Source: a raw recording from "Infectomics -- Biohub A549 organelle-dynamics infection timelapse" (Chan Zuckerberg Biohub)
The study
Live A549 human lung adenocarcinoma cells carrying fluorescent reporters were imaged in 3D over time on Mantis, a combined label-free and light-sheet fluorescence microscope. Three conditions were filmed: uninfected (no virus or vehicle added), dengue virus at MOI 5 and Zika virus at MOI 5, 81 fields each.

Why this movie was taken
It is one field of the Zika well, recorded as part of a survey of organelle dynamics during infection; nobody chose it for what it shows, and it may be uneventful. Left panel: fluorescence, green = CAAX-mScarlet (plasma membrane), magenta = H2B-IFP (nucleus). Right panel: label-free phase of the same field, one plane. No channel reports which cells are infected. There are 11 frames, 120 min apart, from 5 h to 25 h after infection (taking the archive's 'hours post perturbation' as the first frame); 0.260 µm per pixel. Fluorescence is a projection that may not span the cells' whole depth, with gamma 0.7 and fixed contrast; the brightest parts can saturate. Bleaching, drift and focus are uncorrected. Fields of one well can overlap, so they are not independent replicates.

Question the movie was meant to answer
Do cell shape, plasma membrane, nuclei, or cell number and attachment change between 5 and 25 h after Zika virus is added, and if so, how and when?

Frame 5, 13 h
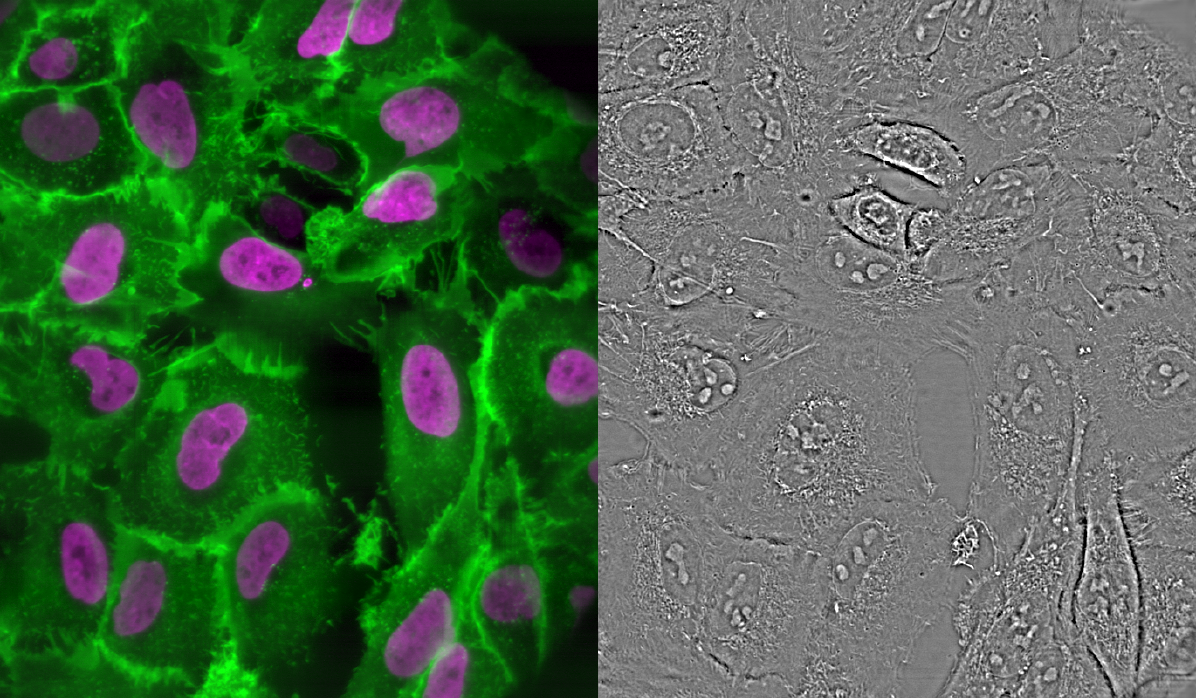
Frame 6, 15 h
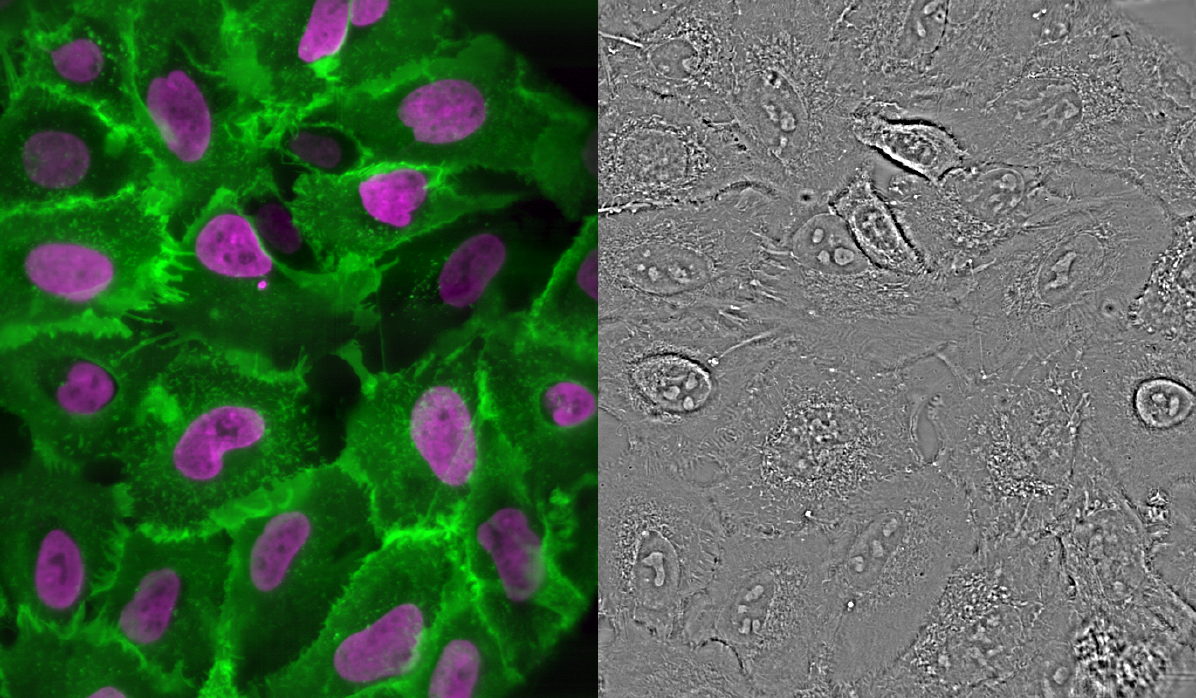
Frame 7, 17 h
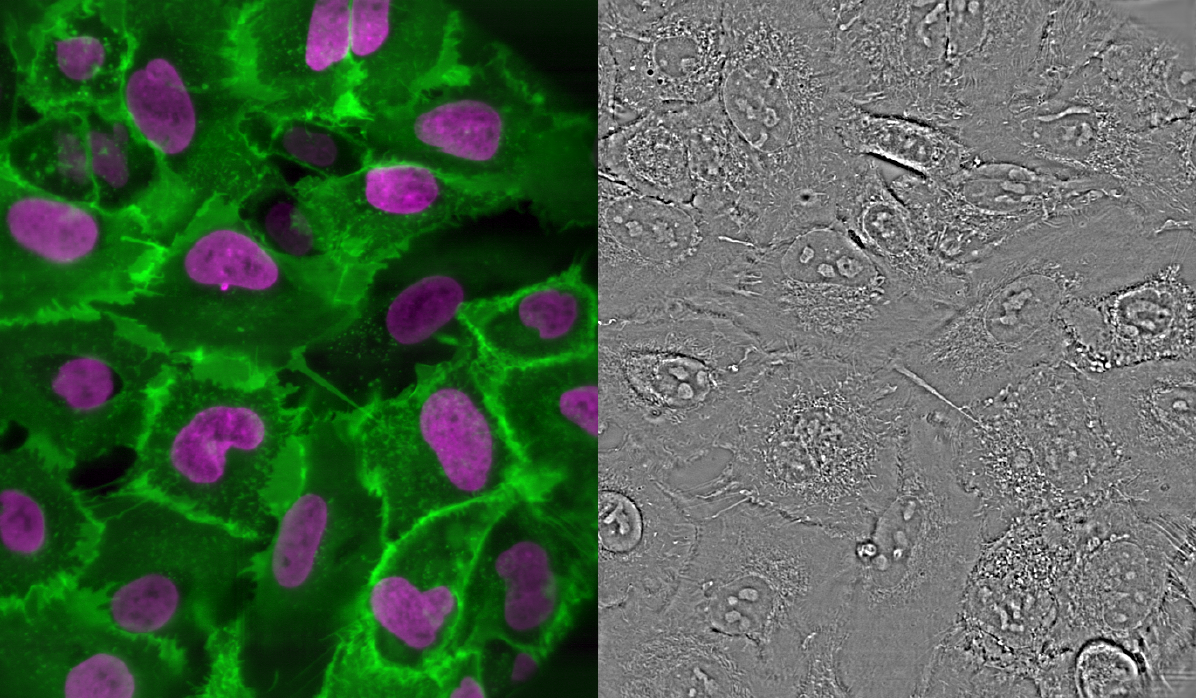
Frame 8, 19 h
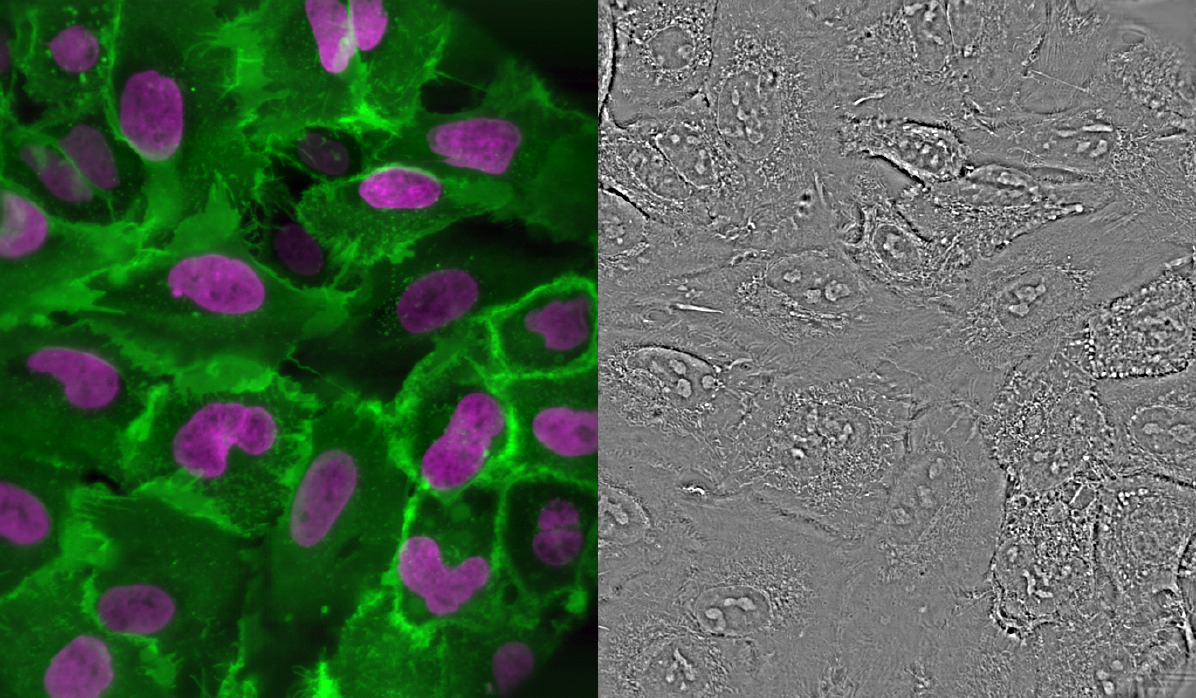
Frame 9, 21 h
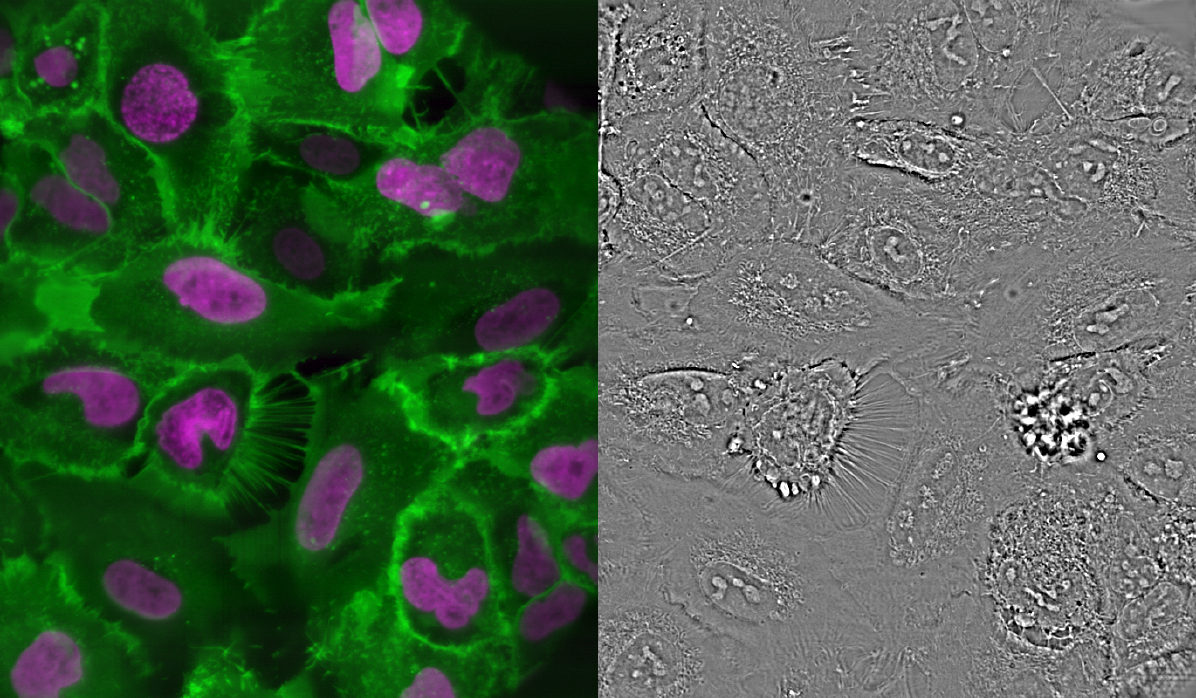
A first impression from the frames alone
Perinuclear granules seem to build up before the nucleus indents, then contraction and death follow. Seen: in the future horseshoe cell, phase already shows a dense granular zone around the nucleus at 13 h, when the nucleus is only slightly bent. It is kidney-shaped at 15 h, a horseshoe at 17-19 h, shrunken on retraction fibres at 21 h and a granular mass at 23 h. Near the lower margin, the granular material first noted at 15 h as possible debris lies close to where the heart-shaped and then V-shaped nucleus appears. Known: flaviviruses reorganise ER next to the nucleus. Inference: granules come first and press on the nucleus. Lipid droplets, lysosomes or mitochondria gathering under stress remain alternatives.

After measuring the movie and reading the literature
Nucleus bends as granules gather before cell death
In one cell exposed to Zika virus, fine granules thickened around the nucleus while the nucleus folded into a horseshoe, and about ten hours later the cell shrank and died; the two changes began together, so the film does not show that the granules came first or caused the bend.

The test that would decide this cannot be run here: nothing marks virus, ER or organelles, nothing was perturbed, and frames are two hours apart. What follows is a description of two cells plus coarse counts.

A cell beside the gap has an oval nucleus from 5 to 9 h. From 11 h it bends, becoming kidney-shaped at 15 h and a horseshoe at 17-19 h. At 21 h the cell has pulled in on retraction fibres, and at 23 h a granular mass with faint chromatin specks lies at its place. Granules thicken around the nucleus over the same hours and are densest near the side it opens to, but they rise almost equally on the opposite side.

The claimed order is not shown. Solidity falls from .970 to .950 and notch-side granularity rises from 23.5 to 27.2 in the same interval, 9 to 11 h. A second, lower cell is compatible with granules first: its cloud is visible at 15 h beside a nearly convex nucleus, notched by 17 h. The 'debris' linked to it is another body. So the order is compatible in one of two cells and proven in neither.

The wider evidence is mixed. Indented nuclei rise from 12 to 24 to 34% of views in three Zika fields and stay at 11, 7 and 12% in two uninfected fields; one Zika field drives much of the middle rise. Notches face the granule peak in 49% of Zika and 26% of uninfected cases, with 25% expected by chance; dengue gives 67% of only nine. Against the pairing, just one of four linked Zika onsets shows a clear sustained granularity rise, six granular Zika tracks never indent, and granularity is alike in all conditions to 19 h. Death followed in three of four indented cells followed by eye; in another field a V-shaped nucleus stays in an attached cell to the end.

The best explanation, about 60%, is the known Zika replication compartment. In SNB-19 cells it matures by 24 h beside a nucleus 'typically distorted into a concave bean-like shape' (PMC8699624). In A549 about 80% of Zika-infected cells have one-sided replication vesicles by 24 h (PMC13288479). Ordinary organelle clustering or general stress remain live alternatives. Phase is one plane and fluorescence a projection, so changes in cell height could add to both signals, though a horseshoe lasting four frames is hard to explain that way.

What may be new is only an unlabelled time course in one cell tied to its fate. Frequent imaging with an ER or NS3 readout, in the same cells, would settle order and identity.

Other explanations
1. Ordinary juxtanuclear organelles (Golgi, ER, lysosomes, mitochondria), with the nucleus bent independently: about 20%. For: one-sided clouds beside oval nuclei; 122 of 138 granular uninfected and 126 of 187 granular Zika nucleus-frames are not indented; tracks above. Against: uninfected notches do not face granules more than chance and do not increase.

2. Stress or pre-death contraction: about 15%. For: granularity jumps to 48 at contraction. Against: both changes begin about 10 h earlier in a spread cell (n=1); in field 007003 a V-shaped nucleus seen by 15 h is still in an attached cell at 25 h.

3. Imaging artefact: about 5%. Phase is one plane and fluorescence a projection, so granules could enter the plane as a cell changes height, and a tilted or folded nucleus could project as a notch. Not excluded for small changes, but the horseshoe persists over four frames and its outline is threshold-stable; sampled neighbours did not change alike. Two-hour sampling could make a short lag look like co-onset.

4. Granules first (the reader's order): not shown. V cell at 15 h compatible (1 of 2); horseshoe co-onset. Any lag under 2 h is invisible.

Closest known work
Nearest: PMC8699624 (opened, passages read). Zika in SNB-19 cells; ER more compact at 12 h, viroplasm mature in 79% of infected cells by 24 h, nucleus 'typically distorted into a concave bean-like shape adjacent to the viroplasm' (text cites Figure 1 and Movie S1). Same: one-sided juxtanuclear material, concave nucleus, timing. Differs: marked cells, another cell line; no per-cell lag or fate in the passages read.

PMC13288479 (opened, passages): A549; about 80% of Zika-infected cells with asymmetric replication vesicles at 24 h; clustering delays death. Same cell line; no nuclear shape in the passages read.

PMC10754076 (opened, passages): live ER imaging in HeLa, clusters converge beside the nucleus, 16-28 h. No nuclear bending in the passages read.

PMC13517270 (opened, passages): NS3 alone builds a similar compartment.

PMC10766649 (opened): SUN2 in flavivirus replication; no match for nuclear shape, indent or deform.

PMC6249643 (not opened; abstract opening): label-free refractive-index gradient rises in other virus infections.

Left as possibly new: only the unlabelled time course in one cell, tied to its fate.

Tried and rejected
- Population lag: 7 linked onsets in six movies (4 Zika, 2 uninfected, 1 dengue), several transient or possible mask errors; too few to estimate a lag, and mostly against the pairing.
- Ring granularity as an infection marker: no difference between conditions up to 19 h.
- Horseshoe cell surviving as the neighbouring crescent cell: rejected on integrated H2B.
- 15 h debris as precursor of the V nucleus: rejected on position.
- Build-up confined to the notch side: rejected, the opposite side rises nearly as much.
- Limits: masks can merge overlapping nuclei; three Zika, two uninfected and one dengue fields used; pooled counts are repeated measures; no significance claimed between conditions.

